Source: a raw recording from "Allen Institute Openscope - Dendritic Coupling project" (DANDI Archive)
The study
Awake, head-fixed mice, free to run on a wheel, view Gabor-patch sequences and natural movies to which they were habituated; later sessions violate the patterns. Paired imaging planes test whether coupling between apical dendrites and cell bodies depends on how well visual input matches predictions.

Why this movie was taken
It is one of many recordings in the collection, not selected for its content. Male mouse 635489 (Cux2-CreERT2;Camk2a-tTA;Ai93, 162 days), posteromedial visual area (PM). Layer 2/3 pyramidal neurons express GCaMP6f (greyscale, brighter when calcium rises). Two simultaneous two-photon planes: left, nominal depth 42 µm, aimed at apical dendrites (may include upper somata); right, 172 µm, aimed at cell bodies. Bright cells may ghost at the same spot in the other panel. Gabor sequences ('rotate' block) run throughout: four 0.3 s images then 0.3 s blank, every 1.5 s. Surprise sequences: 7.8–13.6, 25.9–30.1 and 49.9–50.2 s. Recorded running speed is 0 cm/s throughout. Clip 0–50.18 s, 160 frames, about 0.32 s apart, each averaging three raw frames (9.5 Hz), so single Gabor images are barely resolved. Motion-corrected and denoised by the authors; fixed contrast set separately per panel; orientation may be rotated or mirrored; scale not recorded.

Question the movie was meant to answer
Does activity in either plane change over time, is any change related between planes, and does it differ between regular and surprise sequences?

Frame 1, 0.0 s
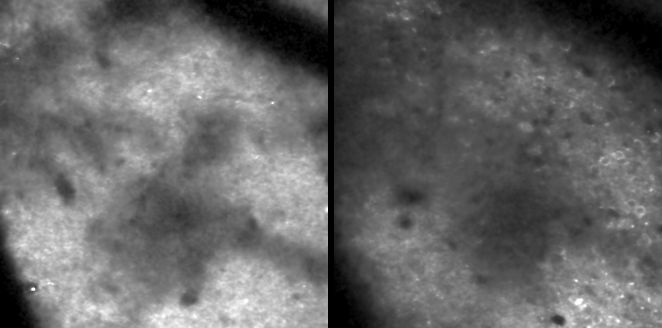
The system is a set of layer 2/3 pyramidal neurons in visual area PM of an awake mouse that is standing still. Each cell body sends an apical dendrite up to a tuft in layer 1. From other work, the tuft receives much of the feedback from higher areas, while basal and perisomatic dendrites collect more of the feedforward visual drive. Spikes open calcium channels at the soma and can propagate back into the dendrites, and strong tuft input can trigger local dendritic calcium events. GCaMP6f reports both. The experiment asks whether the two compartments stay coupled when a Gabor sequence breaks the learned pattern.

At this moment a regular sequence is running. In the shallow plane, finely textured neuropil, probably densely packed tuft branches, glows diffusely, with only a few bright puncta. Broad branching shadows are probably surface vessels, which absorb light and also dim the tissue below, since a similar dark zone appears in the deep plane. There, many somata appear as rings because GCaMP6f is largely excluded from the nucleus. Most are modest, but a few near one edge of the shadow are much brighter, either firing or simply expressing more indicator. One frame cannot separate these, so this serves as the baseline.

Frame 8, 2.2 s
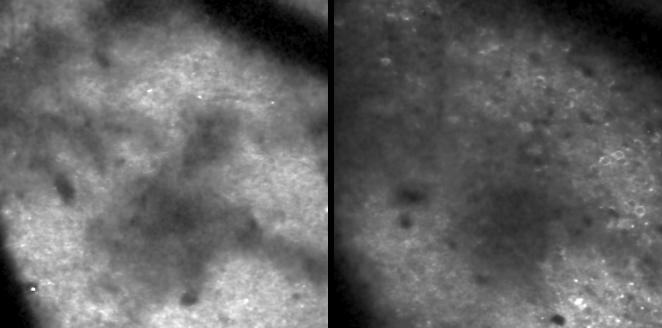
The neurons are firing sparsely while the regular sequence continues. In the deep plane, a soma in dim, sparsely labelled tissue, hardly visible at the start, becomes faintly visible at 1.9 s and clearly bright by 2.2 s. This fast onset fits calcium entry during a short burst of spikes. No matching spot lights up in the shallow plane, which argues against a ghost, but its tuft could lie elsewhere or outside the plane.

The shallow plane shows the opposite trend locally. A small cluster of processes beside a static bright spot near the tissue edge brightens from 0.3 s, peaks at 0.6 s and has nearly faded by 1.3 s, probably a brief calcium event in a few dendritic branches. It differs from the deep event in time and place, so the two do not demonstrate coupling.

The diffuse neuropil is not constant. In both planes together it dims by about 5% between 0.6 and 2.2 s, probably because the summed activity of many fine processes is falling, although light shared between planes or a brightness change from blood flow could contribute.

The brightest deep somata near the shadow's edge stay bright throughout, which favours high indicator expression or sustained activity over a single transient.

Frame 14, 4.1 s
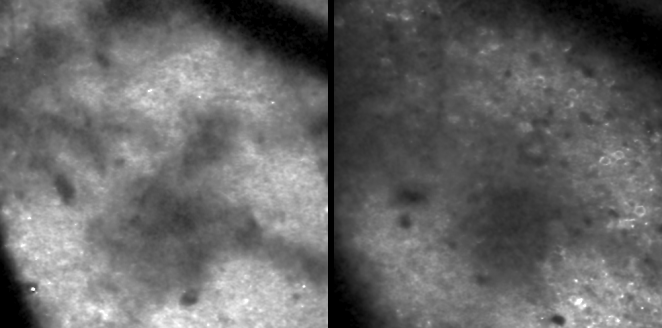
The active deep neuron is recovering while a wider wave of activity passes through PM. Its soma is brightest at 2.2 s and already close to its starting level by 2.5–2.8 s, which supports the reading of a brief spike burst followed by calcium clearance. It then creeps up slightly towards 4.1 s, so low-rate firing may be resuming.

From 2.8 to 4.1 s the diffuse signal rises by about 6% in both planes at once, most clearly in the same well-labelled patches on either side of the vascular shadow. It probably reports summed calcium in many fine dendrites and axons, though light shared between planes would exaggerate the match.

Smaller events stand out above it. A shallow punctum near the tissue edge brightens from 3.2 s and peaks near 3.8 s. At 4.1 s another shallow punctum, far across the plane beside a small dark spot, brightens in the same frame as a bright, elongated profile in the deep plane. The two lie on the same side of the field but clearly apart, so this is not a ghost. They may be processes of one neuron, but a single coincidence during a general rise is weak evidence.

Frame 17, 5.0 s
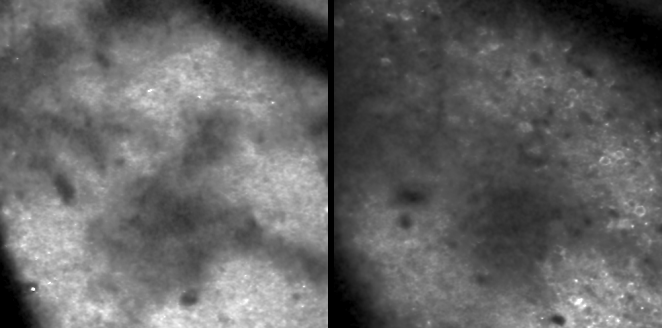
Two separate processes, one in each plane, finish a shared calcium event as the network quietens. The shallow punctum beside the small dark spot is brightest at 4.4 s and has lost much of its extra signal by 5.0 s. The elongated deep profile that brightened with it is high at 4.1 and 4.4 s and near baseline by 4.7 s. The longer tail in the shallow process could reflect slower calcium clearance in a thin branch or a weaker continuing input. If both belong to one neuron, spikes invading its tuft would explain the near-simultaneous onset. Independent processes driven by the same input would look the same.

The diffuse neuropil falls by about 5–7% in both planes from 4.1 to 5.0 s, so the wider rise was brief too. The very bright static spot near the dark corner barely changes, so it probably reports high fixed fluorescence and not activity. The brightest deep somata also remain steady.

The regular sequence continues unchanged across this rise and fall, so PM's ongoing activity already varies before the first surprise at 7.8 s.

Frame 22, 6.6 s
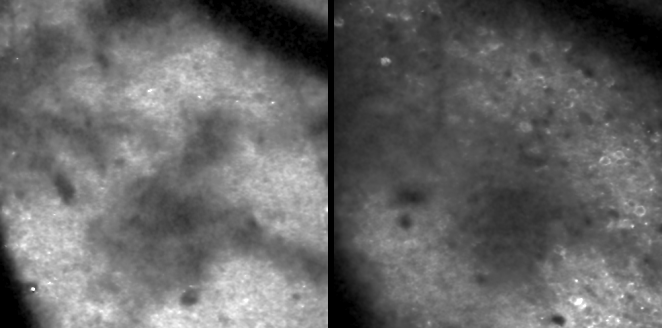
Individual layer 2/3 neurons fire in turn while the regular sequence continues. In the deep plane, a soma at the border between the dim zone and the bright tissue is near baseline through 5.7 s, jumps in brightness at 6.0 s, stays high at 6.3 s and has largely faded by 6.6 s. This brief transient probably reflects only a few spikes.

As it recovers, the soma in the sparsely labelled tissue that fired at 2.2 s brightens sharply at 6.6 s, more strongly than before. Its signal had been slightly raised since about 5 s, so a low firing rate may have preceded this burst. The staggered onsets suggest that each cell follows its own input on top of any shared drive.

A shared component is visible as well. The diffuse neuropil of both planes rises by about 5–6% between 5.4 and 6.6 s, probably as many fine processes become more active together. No distinct shallow spot brightens at the two somata's positions. This argues against ghosts, but cannot rule out dendritic responses, because these neurons' tufts cannot be traced here.

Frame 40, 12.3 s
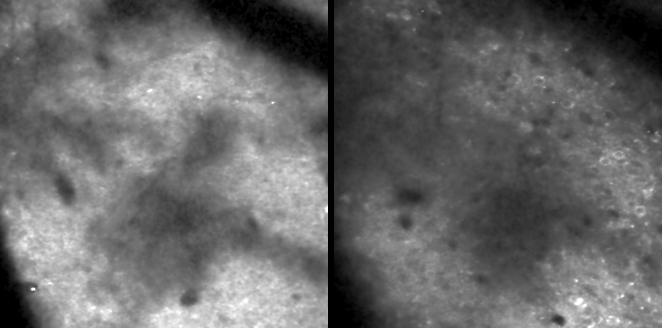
The first surprise sequences begin at 7.8 s, and their first few seconds bring no abrupt population response in PM. The diffuse signal is slightly high in both planes but wanders by only a few percent, much as it did during regular sequences, until it starts to rise at 12.3 s.

Single events continue. In the deep plane, the soma that fired at 6.6 s decays unevenly, with a small second rise near 8.2 s, and reaches background over the following seconds. A small profile in the dimmer tissue flashes at 7.3–7.6 s and is gone by 7.9 s, so it also precedes the surprise. It is a different site from the soma that fired at 6.0 s. In the shallow plane, the processes beside the static bright spot brighten again at 7.6–8.2 s, more weakly than at 0.6 s. Their onset comes just before the first surprise sequence, so that sequence cannot have started the event.

A deep profile in the bright tissue near the field edge brightens at 12.0–12.3 s, and a faint profile at the opposite edge appears. One of two adjacent ring-shaped somata slowly loses definition while its neighbour holds steady, so a uniform focus shift would not explain it. A weak mismatch response could still need trial averaging.

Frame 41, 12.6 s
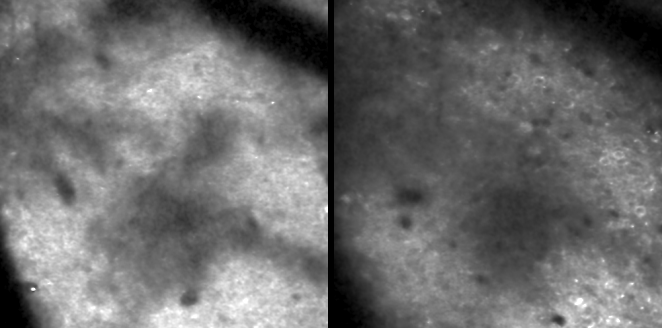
PM's population activity surges: this is the largest diffuse rise of the clip so far. In a single 0.3 s step from 12.3 to 12.6 s, the neuropil brightens by about 4% in the shallow plane and 7% in the deep plane, across nearly all labelled tissue. The vascular shadow and the unlabelled margins change least. Calcium entering many fine dendrites, axons and out-of-focus somata together would produce this, and it would also veil the ring-shaped somata, making their outlines look softer. The fine texture of both planes is otherwise preserved, with no sideways movement, so a large depth shift is unlikely to be the main cause, although a very small one cannot be excluded.

A profile in the deep bright tissue also begins to brighten, and a small profile at the far edge stays lit.

The surge comes just after the fourth surprise sequence begins at about 12.3 s. A mismatch-related or arousal-related burst is possible, yet the three earlier surprise sequences brought nothing comparable. The near-identical timing in both planes could reflect shared input to both compartments, but out-of-focus light and crosstalk also mix the two signals, so it does not by itself show somato-dendritic coupling.

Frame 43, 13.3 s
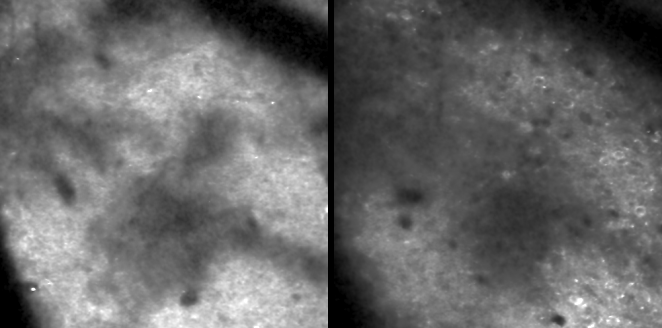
The population surge subsides while single neurons fire within it. From 12.6 to 13.3 s the diffuse signal loses about 5% in the shallow plane and 7% in the deep plane, a decay compatible with GCaMP6f reporting a brief rise in many processes.

In the deep plane, a soma in the bright tissue brightens through 12.6 and 12.9 s and is near background by 13.3 s. As it recovers, another soma at the margin of the dim zone, which cannot be seen at 12.6 or 12.9 s, stands out as a small ring at 13.3 s. Neighbouring rings hold their shape, so this onset fits calcium entry during a short burst of spikes. It lies well away from the neurons that fired at 2.2 and 6.0 s, so it is a further active cell. The small profile at the far edge loses its brightness over the same interval.

No spot appears at the new soma's position in the shallow plane, which argues against a ghost. These two somatic events and the surge fall late in the surprise block, but single cells also fired during regular sequences, so neither onset alone shows a mismatch response.

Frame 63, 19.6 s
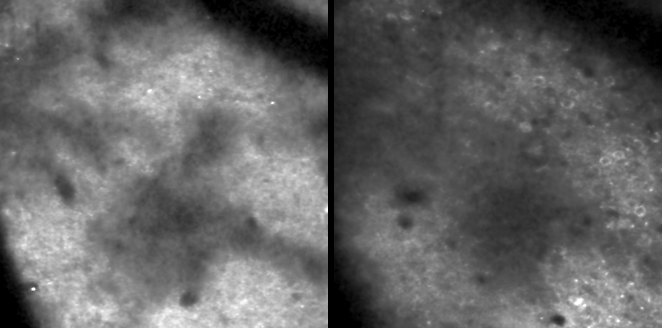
Regular sequences resume at 13.6 s, and PM's diffuse activity dips and then recovers to a raised plateau. In both planes the neuropil reaches a minimum near 14.5 s, climbs to about 4–5% above its median by 16.7–18.0 s and falls back by 19.6 s. Such slow, shared swings probably report ongoing population activity, since the stimulus sequence is regular throughout.

The neuron that fired at 13.3 s is gone by 13.9 s, consistent with a few spikes. Several deep neurons or processes then become active during the rise. A very bright profile in the bright tissue flares at 15.8 s and again at 16.7 s, a small profile on the opposite side rises at 15.8–16.1 s, and another near a ring-shaped soma flashes at 16.7 s. A profile between two dark vessel-like patches flashes at 17.0–17.4 s.

In the shallow plane, one bright punctum strengthens gradually, peaks near 17.7 s and weakens by 19.6 s, following the diffuse rise. The far-side pair of rings changes only gradually, without a sudden jump in focus. The deep flares have no clear shallow spots with the same position and timing, so they do not show coupling.

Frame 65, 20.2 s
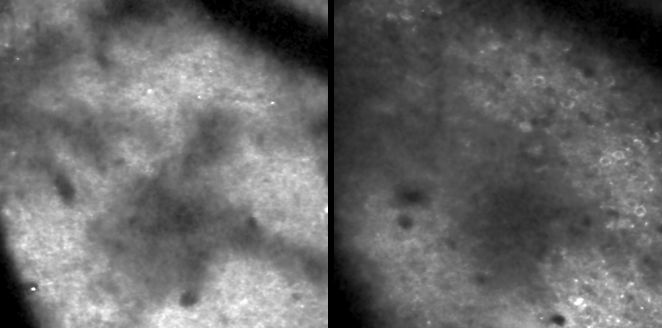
PM's population activity recovers from a brief dip during the regular sequence. Between 19.6 and 20.2 s the diffuse neuropil brightens by about 4% in the shallow plane and 3% in the deep plane, in the same well-labelled patches. This probably reflects many fine processes becoming more active together, and it follows a fall of similar size over the preceding seconds.

One discrete event rises above it. A small profile in the bright deep tissue begins to brighten at 20.2 s, probably a neuron or process starting to spike. The far-side pair of deep somata keeps its ring shape, and the fine texture of both planes is preserved, so a change of focus is not needed to explain these frames.

The shared rise could come from common input to dendrites and somata, but light mixed between planes would look similar. With no distinct shallow process rising alongside the deep profile, this interval adds no evidence that particular somata and dendrites are coupled. It serves mainly as baseline before the next surprise at 25.9 s, and shows that the baseline itself fluctuates.

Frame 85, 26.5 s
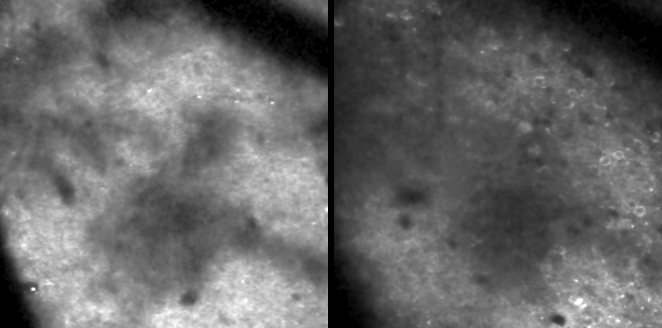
A chain of layer 2/3 neurons fires before the second surprise, including the strongest somatic event of the movie so far. At 20.5–21.1 s a compact deep profile and two separate groups of shallow processes brighten together, while the neuropil peaks, so shared drive is likely. In the shallow plane, processes at one edge then peak at 22.4 s, and those beside the static bright spot, already active at 0.6 s, light up at 22.7–23.0 s.

In the deep plane, a ring-shaped soma peaks at 22.7–23.0 s and one cell of the far-side pair flashes at 23.4 s while its neighbour holds steady. The soma at the border of the bright tissue that fired at 6.0 s becomes intensely bright at 23.7 and 24.0 s, fading over the next second. A small shallow spot with a similar outline appears at the same position in the same two frames. A ghost of this very bright cell is the simplest reading, although its own dendrite rising through the plane could also respond.

None of these pairs repeats here, so coupling remains undemonstrated. At the start of the surprise at 25.9–26.5 s, the neuropil is only recovering from a small dip, without an obvious population response.

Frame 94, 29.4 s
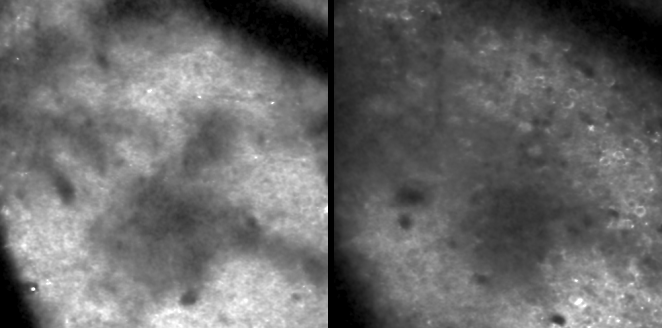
Activity builds through the second surprise block in single cells and then across the tissue. In the shallow plane, a short beaded process at the tissue edge is inconspicuous at 26.5 s, bright at 27.1 and 27.5 s, then faint by 27.8 s. Nearby dark structures hold their shape, so brief calcium entry into a tuft branch is likely.

In the deep plane, a profile at the field edge next to a dark, vessel-like spot brightens from 28.1 s, peaks at 28.7 s and is fading at 29.0–29.4 s. It is one of the strongest deep events so far, probably a vigorous spike burst. A faint shallow spot rises at the same position and time, which a ghost would explain. A compact profile elsewhere in the deep tissue then lights up at 29.0–29.4 s, without a shallow match.

Between 28.4 and 29.4 s the diffuse neuropil also rises, by about 5% in the shallow plane and 7% in the deep plane, probably as many fine processes become active. This falls in the third surprise sequence, but swings of comparable size occurred during regular sequences, so it does not establish a mismatch response. The beaded process and the somata differ in time and place, so they do not show coupling.

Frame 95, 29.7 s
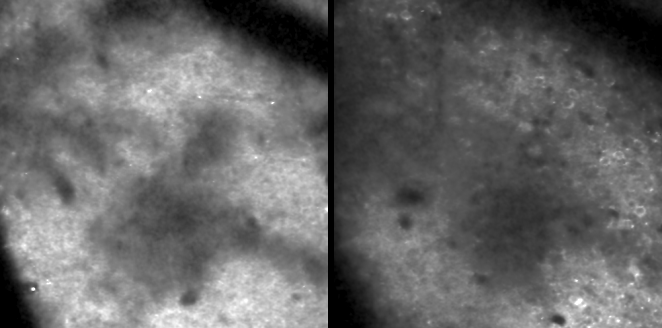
The population rise late in the second surprise block collapses, while one deep neuron recovers and another fires. From 29.4 to 29.7 s the diffuse neuropil drops by about 4% in the shallow plane and 5% in the deep plane, so the raised activity of many processes was brief. Shared calcium clearance after a common burst could explain it.

The compact deep profile, prominent at 29.4 s, is close to background by 29.7 s, so the whole event lasted under about a second. GCaMP6f can decay this quickly after one or a few spikes, so a very brief discharge is likely. In the same frame a different profile in the bright deep tissue reaches its peak, having begun to brighten at 29.4 s. One cell falling as another rises fits separate spike bursts better than a change of focus.

No clear partner for either cell appears in the shallow plane beyond the general fall. Single cells had similar brief transients during regular sequences, so their timing alone does not mark them as surprise responses.

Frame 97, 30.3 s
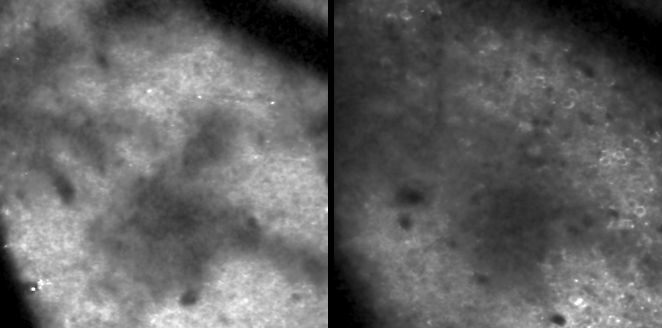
A small group of dendritic processes in the shallow plane becomes active just as the surprise block ends, while a deep neuron recovers and the wider tissue quietens. Beside the static bright spot, several puncta stay close to baseline through 30.0 s, then brighten together at 30.3 s. This is the same site that lit up at 0.6 and 23.0 s, so one tuft, or a few neighbouring branches, is probably firing repeatedly. Another punctum farther along that edge rises weakly. The brightening occurs while the diffuse signal falls by about 5% in both planes, so it is a local event and not part of a general rise.

In the deep plane, the profile in the bright tissue that peaked at 29.7 s is near background by 30.0 s and stays dim, consistent with fast calcium clearance after a few spikes. It is not the profile that peaked at 29.4 s.

The dendritic onset follows the somatic decay and lies far away, so coupling between these two is not shown. Regular sequences resume at 30.1 s, so GCaMP6f's lag prevents assigning the event to either sequence type.

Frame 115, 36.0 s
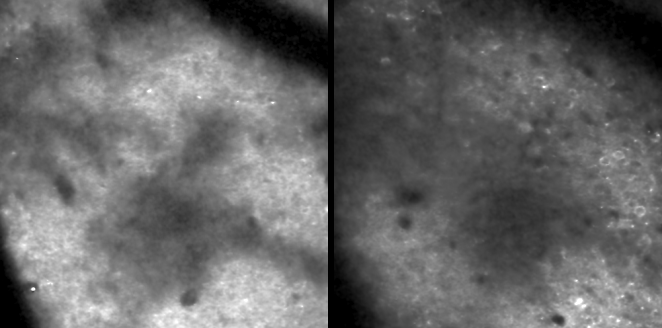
A process in each plane becomes active together, as happened at 4.1 s. At 30.9 s the elongated deep profile beside a ring-shaped soma flares, and in the same frame the shallow punctum beside the small dark spot brightens. The deep profile recovers by 31.9 s, while the punctum lingers to about 32.5 s. They lie apart in the field, so this is not a ghost. The same pair rising twice, this time while the diffuse signal is low and steady, favours two compartments of one neuron or a consistently shared input over chance.

In the shallow plane, the cluster active at 30.3 s is mostly faded by 31.2 s.

In the deep plane, the soma in sparsely labelled tissue that fired at 2.2 and 6.6 s emerges near 31–32 s, jumps at 32.8 s and remains raised to 36.0 s. With clearance taking about a second, this suggests repeated spiking. Near 35.7–36.0 s a compact profile in the bright tissue and another at the field edge light up, probably from new spike bursts without matching shallow spots.

The diffuse neuropil stays low until about 35 s, then rises by about 5% in both planes, so population activity increases again during regular sequences.

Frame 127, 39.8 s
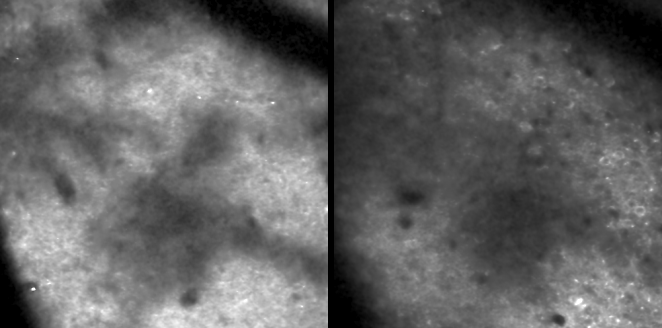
The recurring deep and shallow pair becomes active for a third time. At 37.9 s the elongated deep profile beside a ring-shaped soma brightens, and the shallow punctum beside the small dark spot rises in the same frame, peaking at 38.2 s. The deep profile is back near baseline by 38.5 s, while the punctum fades more slowly. Repeated same-frame onsets make processes of one neuron, or a reliably shared input, more likely than chance.

At 38.2 s many other shallow processes also brighten together across one side of the plane, including a thin, branching segment, and the diffuse shallow signal rises about 4%, against 3% in the deep plane. Calcium entry into several tufts, or a wide-spreading one, is likely. Their shapes are absent from the deep plane, so light leaking from below would not explain them.

Other deep events are separate. The compact profile active at 36.0 s is dim by 36.6 s, when an elongated patch at the border of the bright tissue flares and largely fades by 37.2 s. The soma raised since about 32 s makes a last flash near 37.2 s and fades by 37.9 s, consistent with several seconds of repeated spiking.

By 39.8 s both planes are dimmer again.

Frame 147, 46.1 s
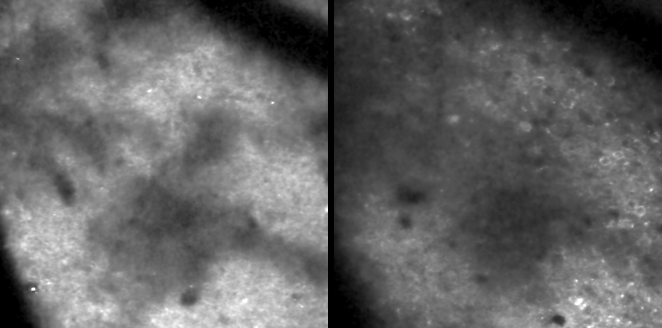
A dendritic segment in the shallow plane produces the most intense local calcium event in that plane so far, during regular sequences. Beside the static bright spot, a short, thick process is inconspicuous at 42.9 s, bright from 43.6 s, extremely bright at 43.9 s and gone by 45.1 s. Nearby dark structures hold their shape, so strong calcium entry fits better than depth motion. The same site was active at 0.6, 23.0 and 30.3 s, so the same tuft is probably firing repeatedly. A local dendritic spike is possible, but so is a burst of somatic spikes invading the branch. The event occurs near a low point of the diffuse signal, so it is not part of a general rise.

In the deep plane, two small profiles in the bright tissue flash at 41.3–41.7 s, and another peaks at 44.5 s. A soma in the sparser tissue brightens at 44.2–44.5 s and stays raised through 46.1 s, suggesting continued spiking. It follows the dendritic event by about half a second and lies far away, so the order does not suggest that this cell drove it.

The diffuse neuropil rises by about 4–5% in one step at 42.6 s in both planes and fades within a second, another brief shared swing.

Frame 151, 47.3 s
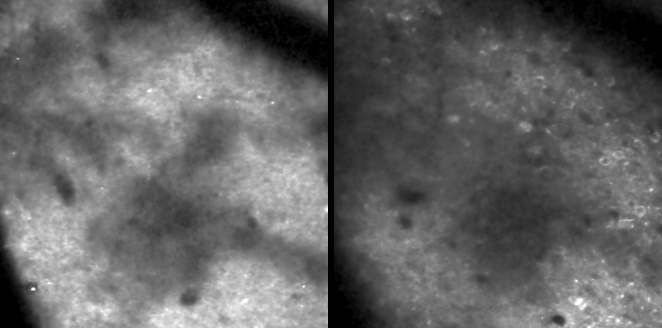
Several deep neurons stay or become active during the regular sequence, and the recurring pair begins to rise again. The soma in the sparser deep tissue remains raised from 46.1 to 47.3 s with only a slight dip, so it probably keeps spiking, unlike the earlier transients that cleared within a second. The soma in sparsely labelled tissue that fired at 2.2, 6.6 and 32.8 s gives a small rise at 46.4 s, and a faint profile near the field's lower tissue is raised at 46.4–46.7 s and gone at 47.0 s.

The filled soma at the dim-zone margin rises sharply at 47.0 s and eases by 47.3 s, probably reporting a few spikes.

At 47.3 s the elongated deep profile beside the ring-shaped soma starts to brighten, and the shallow punctum beside the small dark spot rises slightly in the same frame. This resembles the onsets at 4.1, 30.9 and 37.9 s and supports a consistent link between these two processes. The diffuse neuropil changes little, by about 1% or less across the interval, so this onset is not part of a broad population rise.

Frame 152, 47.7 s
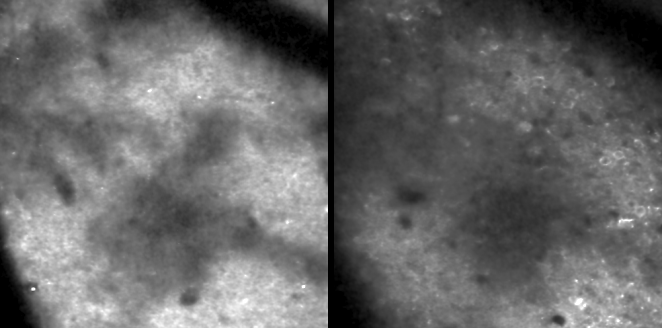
The recurring deep and shallow pair becomes strongly active for the fourth time. By 47.7 s the elongated deep profile flares along its length, and the shallow punctum beside the small dark spot, which began to rise with it at 47.3 s, is also bright. This profile flared with the same punctum at 4.1, 30.9 and 37.9 s, and the punctum had no other comparable event. They lie apart, so this is not a ghost. One neuron whose spikes invade its tuft would explain the pairing, as would a dendritic event reaching deeper branches. Frames 0.3 s apart cannot show the direction, and shared input to two cells remains possible.

A second shallow spot brightens directly over the deep profile. It could be a ghost, but it is a compact spot, unlike the elongated deep shape, and it did not appear with the similarly bright flare at 30.9 s, so a real dendritic response is also possible.

The diffuse neuropil rises by about 4–5% in both planes in this single step, so part of the response may be a shared population drive. The patch that flared at 36.6 s lies elsewhere and stays quiet.

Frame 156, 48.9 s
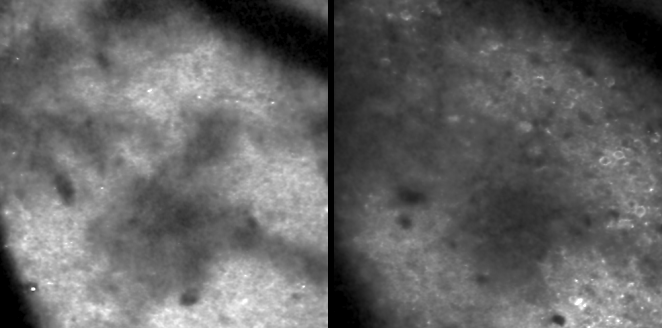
The linked processes recover at different speeds. The elongated deep profile loses half or more of its extra brightness by 48.0 s and is close to its earlier level by 48.3–48.6 s, which fits a short spike burst followed by calcium clearance and GCaMP6f unbinding. The shallow punctum beside the small dark spot stays near its peak at 48.0 s and fades only by about 48.9 s. It outlasted the deep profile after its earlier events too, so slower clearance in this branch, or continued local input, is plausible.

The shallow spot directly over the deep profile fades with it. Matching decay is expected from a ghost, but also from a dendrite driven by the same spikes.

In the deep plane, a thin process near the soma at the dim-zone margin stands out at 48.3–48.6 s and dims by 48.9 s, while that soma shows no clear rise, so it could belong to another cell. The soma in sparsely labelled tissue is slightly raised, perhaps by low-rate firing.

The diffuse neuropil sinks by about 4–5% from 47.7 to 48.9 s in both planes, so the general rise was brief and the network is fairly quiet before the next surprise at 49.9 s.

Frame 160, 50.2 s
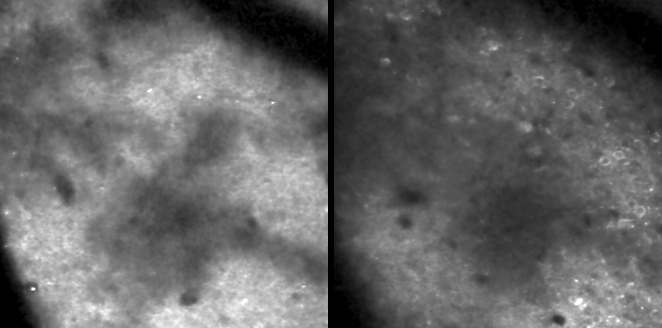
Several deep neurons become active around the last regular sequence and the start of the surprise. The soma in sparsely labelled tissue, already slightly raised at 48.9 s, brightens sharply by 49.5 s, stays high at 49.9 s and is fading by 50.2 s. It is the cell that fired at 2.2, 6.6 and 32.8 s, so it remains among the most active here. A small profile on the opposite side of the deep plane rises at the same time and is also fading. At 49.9 s another profile, in the well-labelled tissue away from the shadow, lights up and stays bright at 50.2 s, while the soma at the dim-zone margin rises modestly. The elongated profile that flared at 47.7 s does not flare again.

In the shallow plane, small puncta brighten at 49.2–49.9 s, and the processes beside the static bright spot rise weakly at 49.9 s, without a deep match at their positions.

The first onsets precede the surprise. The later ones coincide with its start, but frame averaging blurs that boundary, so a mismatch response is not shown. The diffuse neuropil changes by only 1–3%.

Across the clip, single cells, one recurring deep and shallow pair, and shared swings of the whole neuropil all vary over time, but none is clearly tied to surprise.

